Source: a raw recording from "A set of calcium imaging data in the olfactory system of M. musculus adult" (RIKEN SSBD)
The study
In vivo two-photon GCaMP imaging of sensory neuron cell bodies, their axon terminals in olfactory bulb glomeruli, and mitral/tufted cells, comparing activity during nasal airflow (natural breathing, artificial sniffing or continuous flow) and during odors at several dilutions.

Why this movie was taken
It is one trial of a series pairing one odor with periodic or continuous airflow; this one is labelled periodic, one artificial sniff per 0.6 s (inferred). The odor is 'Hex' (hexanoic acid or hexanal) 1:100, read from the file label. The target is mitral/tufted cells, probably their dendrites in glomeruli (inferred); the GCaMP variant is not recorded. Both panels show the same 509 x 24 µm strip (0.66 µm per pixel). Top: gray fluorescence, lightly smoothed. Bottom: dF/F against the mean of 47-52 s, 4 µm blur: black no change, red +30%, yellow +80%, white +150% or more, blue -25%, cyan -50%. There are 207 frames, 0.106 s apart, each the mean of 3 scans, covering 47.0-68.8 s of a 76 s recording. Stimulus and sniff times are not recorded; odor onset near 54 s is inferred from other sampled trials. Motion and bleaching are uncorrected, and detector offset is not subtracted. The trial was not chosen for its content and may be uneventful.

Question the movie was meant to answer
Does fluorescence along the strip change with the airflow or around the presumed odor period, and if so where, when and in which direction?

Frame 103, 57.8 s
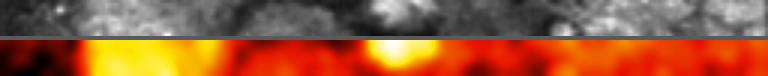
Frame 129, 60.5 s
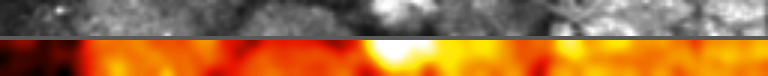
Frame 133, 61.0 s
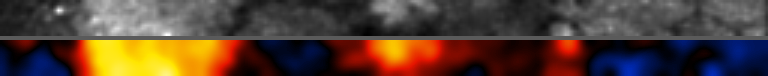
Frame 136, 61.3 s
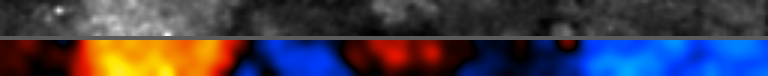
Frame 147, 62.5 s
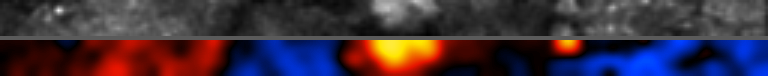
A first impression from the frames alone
Large patch runs opposite to the other patches and rises once more after the last shared odor pulse. Seen: at 57.8 s the large patch stays near 80% or more while the other patches outside the mid-strip core drop. From 60.7 to 61.0 s it climbs from about 40% to 75% while the brightest neuropil empties from about 60% to below baseline. At 61.3, 61.9, 62.5 and 62.7 s it again moves against the mid-strip core and brightest neuropil. Before odor (49.8, 52.5, 52.6 s) it moved with them. Recorded in the notes but not shown here: steady-airflow trials also show the extra rise, then a smooth decay. Inference: a sustained excitation that outlasts the odor is cut at each pulse by inhibition and released when pulses stop. A receptor input with a different phase could explain the offset, but less easily the extra rise without another shared pulse. The off-rise is the most diagnostic part.

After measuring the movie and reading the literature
One glomerulus slips out of step with odor pulses
In 4 of 4 recordings of one field in a mouse smell centre, one glomerulus-like patch starts in step with its neighbours, slips out of step within about two seconds of pulsed odor, and rises once more after their last shared pulse, for a reason these recordings cannot settle.

First, what could not be tested: the cause. No receptor-terminal or glutamate signal, drug, sniff or valve record, dilution series or skipped pulse is available. And one test came out against the first reader: the last rise is also predicted by delayed-excitation models fitted only to earlier data, so it does not by itself show inhibition.

What is seen is firm for one patch in one field. Before odor it brightens with the brightest neuropil at every sniff (opposed in 0 of 24 cycles). In the first three odor cycles it is still in step (0 of 11). By the last cycles it falls on every shared upstroke (13 of 13), after odor likewise (6 of 6, periodic trials), and later it rejoins weakly (1 of 14). Measured as phase, it moves from -13 to about +115 deg during odor and +156 deg after. 'Opposite' is therefore exact only after odor.

The last rise occurs in 4 of 4 trials, by 0.76-0.85, while the other patches measured fall. It exceeds ordinary in-odor rises in both continuous trials, in neither periodic one. The patch then stays above baseline until 1.9-3.0 s after the last shared peak. This is not unique: in both periodic trials the mid-strip core stays up longer.

Averaging three scans per frame limits timing to about 0.1 s but acts on all patches equally. Clipping, motion, repeated frames and excerpting do not explain an opposed, sharply bounded domain.

A slow excitation with a growing pulse-locked cut describes the traces best: band R2 0.90-0.98, and lower error over the unseen last rise in 6 of 8 fits. An adapting delayed input did better in 2 of 8, and the comparison favoured the first model on the slow tail. A free-sign fixed kernel barely beat a positive one in most fits. Against delay stand the prompt onset and gradual drift. I put 65% on sustained drive with pulse-locked reduction at some stage, and 40% on inhibition inside the bulb. Depolarization block of receptor neurons would look the same; PMC8092659 describes the underlying inactivation. Glutamate imaging showing that input often matches output (PMC8059884) supports caution.

The nearest opened paper, PMC7378796, reports mitral phase advance with odor drive. OFF responses are known too (PMC3578271; PMC6397952). What may be new is one glomerulus-like patch drifting to opposition and returning as its excitation fades. The likely source, Iwata et al. 2017, could not be opened and may already show it.

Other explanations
1. Receptor neurons pushed into depolarization block at each pulse (25%). Same predictions as inhibition; untested. PMC8092659 states that prolonged receptor current inactivates sodium channels.
2. Late receptor input with adaptation (25%). For: L's next peak follows each late shared peak by a steady 0.42-0.53 s; the model predicts the last rise and wins 2 of 8 held-out fits; allowing negative weights in the fixed kernel barely helped in 7 of 8 fits, so no sign of inhibition there. With RR as drive, fixed-delay early phase error was only -24 to -26 deg in 3 of 4 movies (-72 in the fourth; -67 to -100 with core). Against: prompt onset, gradual drift, fixed-delay band R2 of 0.42-0.74 for L against 0.90-0.99 for P2, tail missed.
3. Clean-air washout of residual odor: possible for the periodic notches at 61-63 s only.
4. Mitral phase advance with drive: overlaps the best account as a description; cell type unknown.
5. Artefact of motion, averaging or display (<3%).
6. Unrecorded odor pulse at about 60.8 s (<5%): RR, P2 and core all fall then in 4 of 4.

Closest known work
Nearest opened: PMC7378796: putative mitral cells advance firing with odor drive (268.6 to 206.7 ms after inhalation), tufted cells do not. Same: odor-driven phase advance. Left as possibly new: gradual drift to a third of a cycle, near antiphase after odor, return to in-phase, in one glomerulus-like patch.
PMC3578271 (opened): OFF responses and rebound in juxtaglomerular neurons; differs in cell type.
PMC6397952 (opened): mitral/tufted cells signalling concentration decrements; spikes, concentration steps.
PMC8059884 (opened): glutamate input can be biphasic or return slowly and closely matches mitral/tufted calcium; favours input rivals.
PMC8578712 (opened): mitral/tufted suppression survives GABA-B block.
PMC8092659 (opened): receptor-neuron inactivation.
PMC8127944, PMC3610170, PMC3027679, PMC10957668, PMC6597857 (opened): no matching case in the passages read. PMC8275716 (opened): search words absent.
Iwata 2017: not opened.

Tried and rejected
Could processing produce it? Each frame averages 3 scans (0.106 s, 5-6 frames per 0.6 s cycle): this limits timing to about 0.1 s but applies to all patches alike and cannot turn one against the rest. The 0.1-0.2 s trough lags are only 1-2 frames. The excerpt starts at 47 s, long before the effect. Phase was band-filtered, which smears transitions by a cycle or so, but the per-cycle counts use unfiltered traces. Clipping (>=250) is 0.04-0.5% of L pixels and 0.2-0.8% of RR during odor, 3-4% in the core, so core amplitude is somewhat blunted. Bright-spot motion SD 0.1-0.3 display px, no repeated frames. Phase domain sharp-edged at x about 75-240 in 4 of 4. Offset unsubtracted: sizes unreliable, signs unaffected.
Rejected: off-rise as proof of inhibition; a uniquely prolonged response; a special rebound in periodic trials; fixed delay as a full account.

